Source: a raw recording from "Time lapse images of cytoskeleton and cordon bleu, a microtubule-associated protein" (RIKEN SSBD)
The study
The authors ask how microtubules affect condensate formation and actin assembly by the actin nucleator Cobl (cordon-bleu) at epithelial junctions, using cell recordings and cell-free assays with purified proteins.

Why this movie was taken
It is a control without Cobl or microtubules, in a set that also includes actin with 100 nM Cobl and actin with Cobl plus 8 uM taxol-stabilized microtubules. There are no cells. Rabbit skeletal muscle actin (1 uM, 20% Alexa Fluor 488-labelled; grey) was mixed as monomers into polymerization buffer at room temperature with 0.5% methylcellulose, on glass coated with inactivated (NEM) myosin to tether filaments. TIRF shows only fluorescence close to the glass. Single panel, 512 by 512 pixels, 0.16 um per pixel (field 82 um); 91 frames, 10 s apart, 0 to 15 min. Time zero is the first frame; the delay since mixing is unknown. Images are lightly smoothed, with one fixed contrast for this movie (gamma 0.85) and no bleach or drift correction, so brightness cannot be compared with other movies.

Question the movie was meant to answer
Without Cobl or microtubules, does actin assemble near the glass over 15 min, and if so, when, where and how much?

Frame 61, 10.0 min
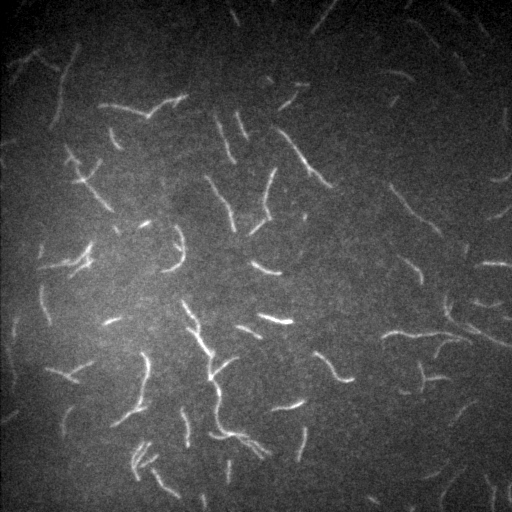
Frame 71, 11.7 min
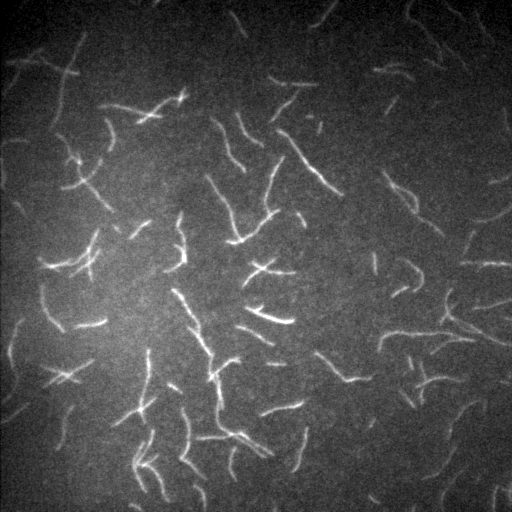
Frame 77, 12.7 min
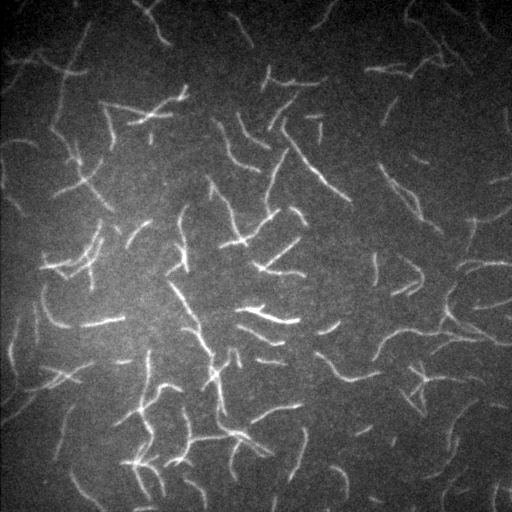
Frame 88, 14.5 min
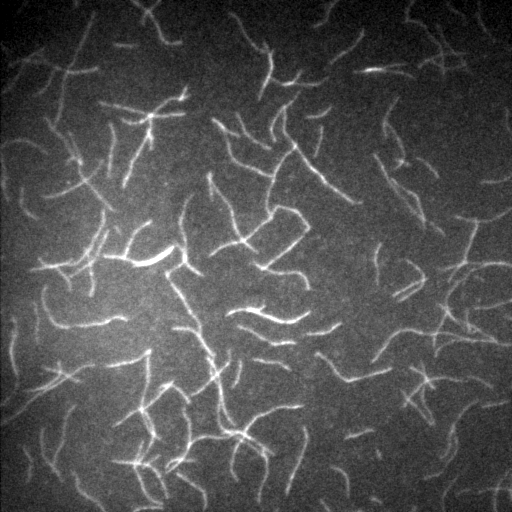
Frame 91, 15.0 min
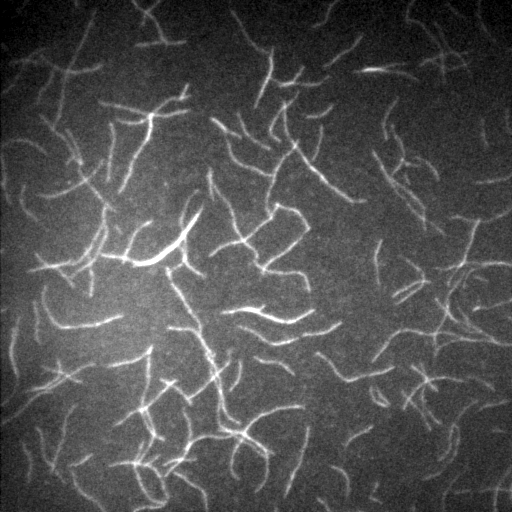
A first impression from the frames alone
A thick actin bundle reaches the glass although no crosslinker was added. Seen: at 14.3 min a curved bar appears, much brighter than nearby single filaments; its visible length goes from about 7 to about 14 um by 14.7 min and then holds. Known: at roughly 1 um per minute, growth cannot add this length, and methylcellulose can bundle actin by crowding. Inference: a bundle that formed in solution settled progressively into TIRF range. Bundled actin in solution would be under-counted at the glass, and bundling seen in the Cobl movies could not be credited to Cobl without this baseline.

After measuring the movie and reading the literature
Small ready-made actin bundles land without added crosslinker
In 2 of 3 actin-only control recordings, a few small actin bundles (three events in all) appeared on the glass within seconds, far too fast for growth, so they had most likely formed just above it; why the filaments stuck together was not tested.

What could not be tested comes first. Nothing above the glass was imaged, the bar is clipped, frames are 10 s apart, and methylcellulose was never varied. The cause of the bundling is therefore untested, and landing is inferred.

What is seen is one clear event in this movie. A thin filament lands at frame 85 across the end of an older one, its free arm swinging. At frame 87 a saturated curved bar appears with its left end fixed, and by frame 89 it lies along a 14 um path. No bar-like signal precedes it there, and each section brightens within one or two frames. It gains about 6 um in 10 s; the surface filament measured grew at about 1.3 um/min. Neighbours stay put. Growth, drift and zipping of visible surface filaments are poor explanations.

How thick it is remains uncertain. Unclipped flanks give 3.0-3.3 single filaments on the left and 2.1 distally, but lower bounds are only 1.5 and 1.7, reference filaments vary 1.5-fold, other nearby segments reach half the bar's fitted intensity, and two detectors did not mark it as exceptional. Two or three filaments is the fair reading, and one filament close to the glass keeps about 10%.

Two further events occur in ctrl3, making three in 2 of 3 actin-alone movies. One bundle appears in a single frame at 43, very roughly six times brighter per length than nearby singles, and its lower tip later separates into several filaments. However, surface filaments were already at its upper end and may have joined it. A bright node with arms lands at frames 41-42. A third candidate was built from surface filaments, so both routes exist. None was recognised in ctrl1 or three Cobl movies, but the search could have missed them.

The first reader's landing interpretation is likely (about 0.85). Crowding is plausible (about 0.7); the bright nodes in ctrl3 leave room for an aggregate or shed myosin. Under-counting of actin at the glass, and any bias in the Cobl comparison, are not shown. Contrast and clipping exaggerate the bar, but no smoothing could create it.

The source paper was not readable. Crosslinker-free bundling in methylcellulose TIRF assays is in print (PMC3281059), as is bundling above 0.2% methylcellulose with a network at 0.5% (PMC2443286). Only the frame-by-frame landing is left, a small detail of a known assay caveat.

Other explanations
1. Zipping of surface filaments: about 4% for the main bar (no filaments on the path beforehand, no neighbour lost); more likely as a contribution in ctrl3, and a third ctrl3 candidate was clearly built this way.
2. Growth of one filament: under 1%.
3. Single filament closer to the glass, exaggerated by clipping: about 10%. For: lower bounds 1.5-1.7, 1.5-fold spread among references, unremarkable detector rank. Against: flank ratios 2.1-3.3 and greater apparent width (0.76-0.80 against 0.63-0.68 um, clipped fit).
4. Folded (racquet-like) filament, also preformed: about 5%; would give 2-3 strands; no loop seen.
5. Aggregate or shed NEM-myosin as organiser instead of crowding: about 20-25%. Bright nodes on both ctrl3 objects favour it; none is visible on the main bar, where saturation could hide one.
6. Assembly within 10 s just above the glass: cannot be separated from landing.
7. Drift, refocus or splice: under 1%; mean level steady at 79-80 and neighbours fixed.
Could image processing make it? This is single-plane TIRF with no projection described. Light smoothing cannot make a new 14 um object. Clipping, gamma and fixed contrast can exaggerate its thickness, and 10 s sampling hides the landing itself.

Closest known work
Nearest: PMC3281059 (opened, passages), Hu and Kuhn. Crosslinker-free actin bundles in motility buffers and TIRF; with 0.25% methylcellulose and 1 mM Mg2+ they are seen after 30 min, sooner with more Mg2+; depletion and polycations named as causes. Same: bundling without a crosslinker in a methylcellulose TIRF assay. Differs: those passages score overlapping filaments and do not describe a preassembled bundle being laid down.
PMC2443286 (opened, passages), Kohler et al. Above 0.2% methylcellulose bundles F-actin, with a bundle network at 0.5%, and a warning for biochemical assays. Differs: about 10 uM F-actin in bulk, not 1 uM polymerizing actin.
PMC8319318 (opened, passages): filaments land and bundle, but with anillin.
PMC2538570 (opened, no matching passage): not a match.
PMC10216264, PMC8662701: abstracts only.
Left as new: only the frame-by-frame landing of three objects, a detail of a known caveat.

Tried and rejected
Two automatic landing detectors. The first ranked the ctrl3 bundle first at 2.07, although manual profiles give very roughly 6 times, and the ctrl2 bar at 1.58, below some Cobl landings (up to 1.71). The second did not list the ctrl3 bundle in its top five and gave the ctrl2 bar 1.43. Clipping, uneven light and few references spoil both; they fail their positive controls, and no rate comparison is claimed. One ctrl3 reference (0.04, frame 50) missed its filament. One growth series had a broken segmentation (4.5 um at frame 38) and was not used. A third ctrl3 candidate was assembled from separate surface filaments over many frames. A bright cobl_MT1 structure lies in a mesh where landing and zipping cannot be told apart.

